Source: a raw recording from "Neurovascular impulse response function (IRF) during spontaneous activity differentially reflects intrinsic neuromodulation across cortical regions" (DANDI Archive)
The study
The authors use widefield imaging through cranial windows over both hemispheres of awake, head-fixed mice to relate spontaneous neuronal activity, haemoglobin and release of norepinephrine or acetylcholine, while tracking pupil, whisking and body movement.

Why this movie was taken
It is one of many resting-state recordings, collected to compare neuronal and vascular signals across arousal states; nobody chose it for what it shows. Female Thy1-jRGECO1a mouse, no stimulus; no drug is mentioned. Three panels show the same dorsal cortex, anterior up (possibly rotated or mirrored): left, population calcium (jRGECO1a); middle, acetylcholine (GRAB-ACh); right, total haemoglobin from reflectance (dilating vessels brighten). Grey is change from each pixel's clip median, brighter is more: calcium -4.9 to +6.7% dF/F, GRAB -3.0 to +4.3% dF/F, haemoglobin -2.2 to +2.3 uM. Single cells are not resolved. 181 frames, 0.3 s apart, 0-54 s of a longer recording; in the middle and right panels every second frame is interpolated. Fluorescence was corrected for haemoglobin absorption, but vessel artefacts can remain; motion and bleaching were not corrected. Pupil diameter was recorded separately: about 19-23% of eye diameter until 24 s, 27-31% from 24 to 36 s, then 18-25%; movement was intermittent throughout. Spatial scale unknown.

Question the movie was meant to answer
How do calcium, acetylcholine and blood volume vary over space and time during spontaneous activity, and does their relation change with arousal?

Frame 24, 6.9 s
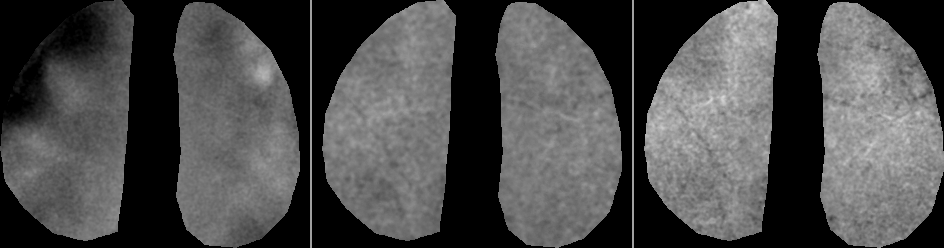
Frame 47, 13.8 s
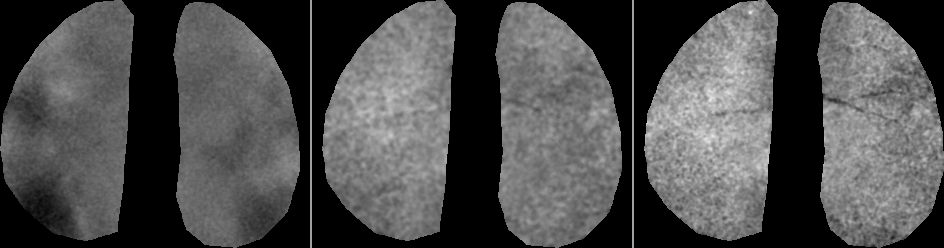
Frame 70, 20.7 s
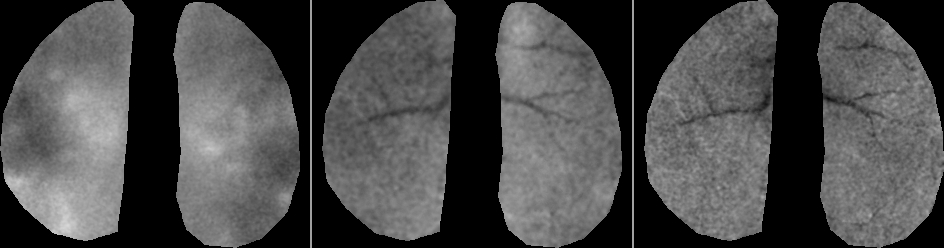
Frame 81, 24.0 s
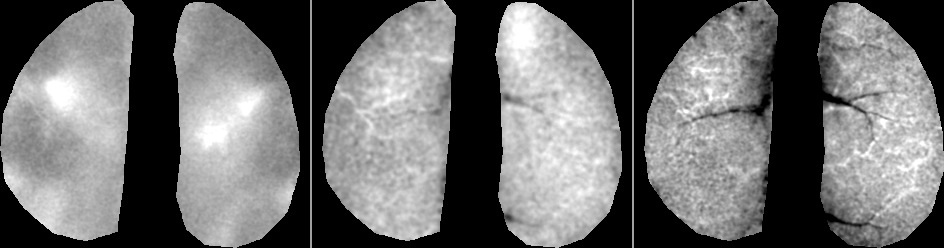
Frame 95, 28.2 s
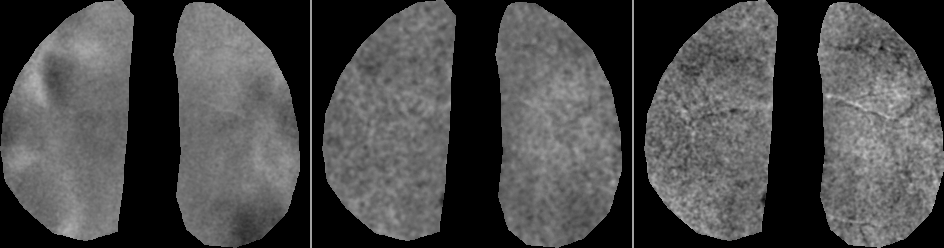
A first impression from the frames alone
Acetylcholine pulses accompany medial, central or posterior firing, while equally strong lateral bursts occur with low acetylcholine. Seen: acetylcholine is high with broad or medial-posterior firing at 24.0, 30.0, 39.9, 45.6 and 49.8 s, and low during strong lateral or anterolateral bursts at 4.5, 37.2, 38.4 and 54.0 s. From the notes: the association is 0.78 for medial, central and posterior firing and 0.44 for lateral firing, all 14 clear pulses had such firing within the preceding 0.9 s, and other recordings in the set agree. Inference: where a burst occurs may matter more for acetylcholine than how strong it is, either because medial cortex shares a basal forebrain or movement drive or because medial and frontal cortex itself recruits cholinergic neurons.

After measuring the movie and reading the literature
Acetylcholine follows midline more than side cortex activity
In five short clips from two awake mice, the cortex-wide rise and fall of acetylcholine matched activity in the middle of the cortex better than activity along its sides. A likely but untested reason is that midline activity and acetylcholine both rise when the animal moves or becomes alert.

Two tests that the interpretation needs could not be run: movement matching finer than 2 s, and a ligand-insensitive sensor. The cause is untested.

What is seen: acetylcholine rises and falls over dorsal cortex almost as one signal (88% of variance). Medial calcium matches it better than lateral calcium (r 0.71 vs 0.40), and with both in one model lateral calcium adds nothing. The direction is the same in 5 of 5 acetylcholine clips from two mice. The strength is less certain: bootstrap intervals exclude zero in 5 of 5, but circular shifts are clear in only 2 of 5. Acetylcholine is above its mean after 17 of 20 medial-only peaks and 5 of 15 lateral-only peaks. The one norepinephrine clip shows no clear difference but is a weak control.

Some examples fail. The lateral burst at 38.4 s sits at mid-level acetylcholine, and 10 of 13 pulses, not all, follow medial, central or posterior firing, against 41% by chance. Most bursts involve both regions, and lateral patches range from 0.10 to 0.68.

Could the processing have made it? Every second acetylcholine frame is interpolated; real frames give the same result. Subtracting a pixel's median cannot change a correlation. Equal-size patches remove the averaging concern. The 54-s excerpts are short, which is why shift tests are weak. Red-to-green crosstalk is real (3-9%), but subtracting it leaves the asymmetry, and the sensor over lateral cortex still follows medial calcium best. Haemoglobin and midline shifts accompany pulses, yet removing them leaves 0.51 against 0.09.

The likeliest biology is shared behavioural state, by inference. Acetylcholine follows whisking, and medial calcium follows movement more than lateral calcium does, in 5 of 5 clips; the two coupling maps look alike. Anterolateral cortex of jRGECO1a mice is known to fluctuate most at rest (PMC10592480), and cholinergic axons carry a broad movement signal (PMC10238096). Against this, the asymmetry persists in quieter frames in 5 of 5 clips, and medial coupling survives removal of 2-s movement and whisking (0.60). Against a purely regional rule, lateral coupling then survives too (0.50 here; 0.54 vs 0.54 in clip 62).

The nearest paper opened, PMC10592480, describes the resting lateral fluctuations; what is added here is simultaneous acetylcholine. The record and abstract do not report it. The source paper and Lohani et al. 2022 could not be read, and the latter may already show it. I treat this as a new case of a known kind.

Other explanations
1. PLACE MATTERS BEYOND MOVEMENT: medial cortex shares basal forebrain input with, or recruits, cholinergic neurons (about 15%).
For: pooled peak contrast +0.68 vs -0.25 SD; medial effect 0.83 +/- 0.25 SD with amplitude and 2-s movement as covariates; asymmetry in low-movement frames.
Against: in 2-s bins, with movement and whisking removed, lateral coupling is nearly as strong in the main clip (0.60 vs 0.50) and equal in 62 (0.54 vs 0.54); single-region peaks are few (20 and 15) from 2 mice; movement matching is coarse. Medial calcium at 0.3 s lead (0.62) beats 0.3 s lag (0.39), but sensor delay alone would do that, so timing decides nothing.

2. OPTICAL CROSSTALK of jRGECO1a into the green channel (real; about 3% as the cause).
For: 3-9% contamination reported in PMC11177117; local GRAB residual 0.085 to 0.135 times local calcium (NE clip 0.02); a sharp same-frame match in clip 46. It probably explains local echoes such as the anterolateral GRAB patch at 37.2 s, and inflates absolute correlations.
Against: subtracting 9% or 20% of calcium leaves 0.66/0.34 and 0.59/0.27; GRAB over lateral cortex correlates with medial calcium at 0.64 and with lateral calcium at 0.47.

3. BLOOD OR BRAIN-MOTION ARTEFACT (about 5%).
For: GRAB correlates at -0.64 with relative midline-strip haemoglobin, and dark midline bands appear at 24.0, 30.0, 49.8 s.
Against: with mean and strip haemoglobin removed, medial/LAT is 0.51/0.09 (others 0.84/0.68, 0.72/0.21, 0.42/0.11, 0.83/0.53). No motion trace was available.

4. CHANCE (about 2%): circular shift is not significant in 3 of 5 clips, but the direction is the same in 5 of 5.

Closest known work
NEAREST OPENED: PMC10592480, passages read. Same: Thy1-jRGECO1a widefield; anterolateral frontal activity fluctuates strongly at rest and low arousal and falls with locomotion. Differs: no acetylcholine recording in the passages found. Left as new: simultaneous acetylcholine is low at some lateral bursts and follows medial calcium better.
- PMC11177117, passages read. Same: jRGECO1a plus GRAB-ACh3.0 widefield, high calcium-acetylcholine correlation at rest in secondary motor cortex, crosstalk measured. Differs: no medial-lateral comparison seen.
- PMC10238096, passages read. Same: cholinergic axons carry a synchronised movement/arousal signal across dorsal cortex. Differs: axons; no regional comparison with local firing in the passages read.
- PMC13251989, first part read. Same: cortical acetylcholine follows facial movement and pupil in three areas. Differs: photometry of the sensor only.
- PMC10661869 (Lohani et al. 2022, 'Spatiotemporally heterogeneous coordination of cholinergic and neocortical activity'): tried, not open. By title the closest of all; it may already contain this result.
- PMC12611781 (Raut et al.): tried, not open.

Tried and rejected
- Crosstalk as the whole cause: rejected by subtraction and cross-region GRAB.
- Haemoglobin or midline shift as the whole cause: rejected by partial correlation.
- Unequal region size or averaging: rejected with 24-pixel patches, medial median higher in 5 of 5 ACh clips.
- Interpolated frames: identified (residual 0.008 vs 0.32), excluded from correlations and from the repeated peak test.
- Saturation: about 0.2% of calcium, 0.15% of GRAB pixels.
- 'All pulses preceded by medial firing': not reproduced, high chance level.
- A check crashed and gave nothing.

